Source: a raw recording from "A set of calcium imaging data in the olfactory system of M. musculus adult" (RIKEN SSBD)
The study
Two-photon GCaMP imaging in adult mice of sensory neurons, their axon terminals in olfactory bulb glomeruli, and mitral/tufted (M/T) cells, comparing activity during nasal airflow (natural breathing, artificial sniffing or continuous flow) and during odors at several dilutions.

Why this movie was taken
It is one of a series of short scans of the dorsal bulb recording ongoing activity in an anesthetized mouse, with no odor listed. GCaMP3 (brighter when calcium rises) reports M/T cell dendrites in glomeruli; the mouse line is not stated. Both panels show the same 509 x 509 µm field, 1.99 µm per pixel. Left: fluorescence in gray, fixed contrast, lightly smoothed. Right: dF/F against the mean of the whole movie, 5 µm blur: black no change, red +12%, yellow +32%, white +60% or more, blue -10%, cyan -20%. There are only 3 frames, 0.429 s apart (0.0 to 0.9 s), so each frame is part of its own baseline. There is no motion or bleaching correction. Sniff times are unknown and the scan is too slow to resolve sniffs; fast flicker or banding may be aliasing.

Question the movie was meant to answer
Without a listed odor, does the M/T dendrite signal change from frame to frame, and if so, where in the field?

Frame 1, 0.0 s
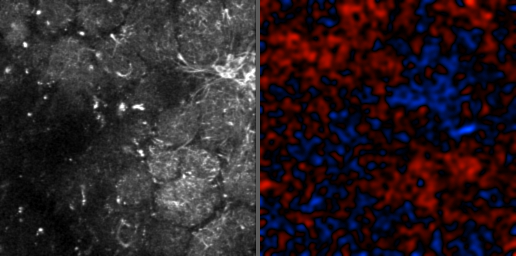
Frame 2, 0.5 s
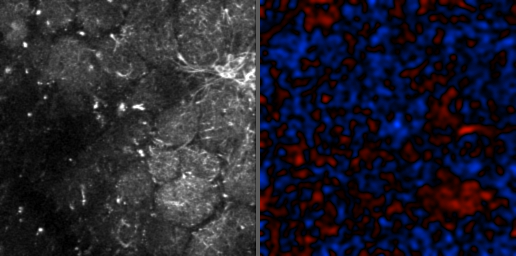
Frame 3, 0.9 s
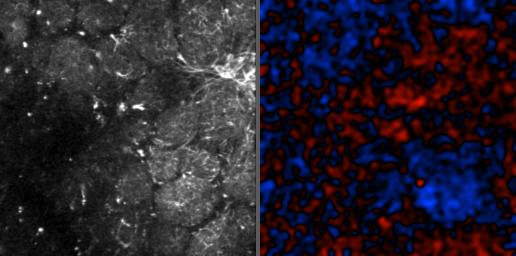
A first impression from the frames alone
A soma-sized spot moves opposite to the glomerulus around it in both the high and the low frame. Seen: at 0.0 s the spot is a small isolated decrease inside a patch above the mean. At 0.9 s the same spot is an isolated increase inside a patch well below the mean. The position matches in the close-ups, so both extremes come from one structure. The notes stress only the late rise. Inference: a juxtaglomerular cell or a branch from another glomerulus could be active out of phase with the local tuft. If it were inhibitory, its rise could accompany the tuft's fall, but one reversal is only a coincidence in time. Each frame enters the baseline, so the early low is partly forced by the late high.

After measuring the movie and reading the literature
One tiny neurite brightens as its neighborhood dims
A thin piece of a nerve-cell process at the edge of one glomerulus becomes about half again as bright in the last of three frames while the tissue around it dims, but its apparent early dip comes only from how the change was displayed, so it does not move opposite to its surroundings twice.

The tests that would decide the interpretation, a longer trace of this spot, a z-stack, a cell marker and a sniff trace, cannot be run. What follows concerns one spot in three frames.

At the seam between the largest lower-right glomerulus and its smaller upper-left neighbor, a short bright piece of process is visible in all three gray frames. In the last frame it is about 49% brighter than in the first two, while the surrounding ring is about 8% dimmer. The rise exceeds noise at that brightness (z about 7.5), covers at least two scan lines, and is not explained by lateral motion, saturation or noisy rows. The late half of the observation is real.

The early half is produced by averaging. Undone from the display, the spot reads 0.298, 0.293 and 0.442, so its first frame is no lower than its second, and ring and spot fall together between them. Opposition occurs in 1 of 2 steps. Replacing the bright third frame by the mean of the first two removes the dip. The soma-like size also fails: the change is about 6 x 4 um at half maximum, and the 5 um blur rounds it.

One process rising once while a tuft falls is not unusual. This movie holds five isolated rises and one isolated fall; two of the five rises have a falling ring. In three strips at 16 Hz, small spots show smooth transients of tenths of a second to about two seconds, and 7 of 76 rise detections coincide with a ring fall as large as here. Stable opposition appears in 0 of 97 segments, or 1 of 97 by a stricter partial test, while strongly opposed injected traces are always recovered. Weak opposition could be missed, and the strips are other fields.

Against my reading: most strip segments are positively correlated with their surround, so independence is partial; only 3.6% of the lit field dims as much as this ring; axial shift is not excluded.

The best reading, by inference, is a transient in one labeled dendrite coinciding with a low phase of the adjoining tuft. The record names M/T dendrites but no mouse line. An inhibitory partner is not supported.

The source paper was not found. Nearest is PMC6597857, where neurons of one glomerulus differ in inhalation-linked timing; PMC3578271 reports activated cells beside inhibited glomeruli, and PMC5890244 diverse sister cells. Only a single unrepeated example remains as new, so this scores low.

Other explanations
1. Local axial movement or another process entering the focal plane: lateral shifts nil and neighbors do not brighten, but no z-stack, so not excluded. About 10%.
2. Shot noise or a detector spike: z 7.5-7.8, at least two scan lines, on an existing segment, rest of the rows flat. About 4%; the file is lightly smoothed, so raw pixel noise cannot be checked.
3. Inhibitory juxtaglomerular process opposing the tuft: would predict a stable negative relation; frames 1-2 move together and strips show 0 of 97 (1 of 97 by the partial test), with strongly opposed injected traces recovered in 97 of 97. Weak or brief opposition would be missed, and the strips are other fields. The record says the label is M/T dendrites. About 3%.
4. Process of a neighboring glomerulus or a sister cell with different sniff phase: a specific form of the best explanation, not separable with three frames and no sniff trace.
5. Two-sided opposition as stated: contradicted by the frame 1-2 data; about 3%.

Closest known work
Nearest: PMC6597857 (opened in passages): two-photon GCaMP6f in mouse bulb; individual tufted and periglomerular cells of one glomerulus differ in inhalation-linked timing, plotted with the glomerular signal (its Fig. 7 by caption); some cells are suppressed by clean-air inhalation. Same: single elements differ from the glomerular sum. Differs: somata, sniff-triggered averages, mostly odor. Left as new: only this single unrepeated example in a fine process without odor.
PMC3578271 (opened in passages): about 90% of odor-responsive juxtaglomerular neurons fire without odor; 8.5% of ON cells lie within 20 um of INHIBITED glomeruli. Odor-evoked, somata, dye; it saw no spontaneous glomerular neuropil transients apart from deep breaths, which differs from the fluctuation here.
PMC5890244 (opened in passages): sister M/T cells show diverse excitation and inhibition; electrophysiology, awake, odor.
PMC7378796 (opened in passages): ongoing sniff-locking of tufted and mitral cells in anesthetized mice with different preferred phase.
PMC3610170 (opened in passages): M/T GCaMP2 signals at glomerular scale.
PMC4219419 (opened in passages): odor responses of TCs, MCs and interneurons, Thy1-GCaMP3 among the lines.

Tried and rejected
My first statement that no isolated falls exist in this movie: the detector in a check divided falls by the earlier, higher value; made symmetric it finds 1 fall, (228,16). Matching strips to this field: raw correlations of 0.52-0.72 were brightness gradients; no match after high-pass. Noise z-scores in near-black tissue: not used. Strip candidates (113,14) in movie 24 and (188,16) in movie 81 have lag-2 autocorrelation of 0.02 and look like noise; (188,16) supplies one of the 7 opposed detections. Most negative lagged correlations (median of minima -0.19 to -0.27 over 17 lags) were not tested against a null and not used.

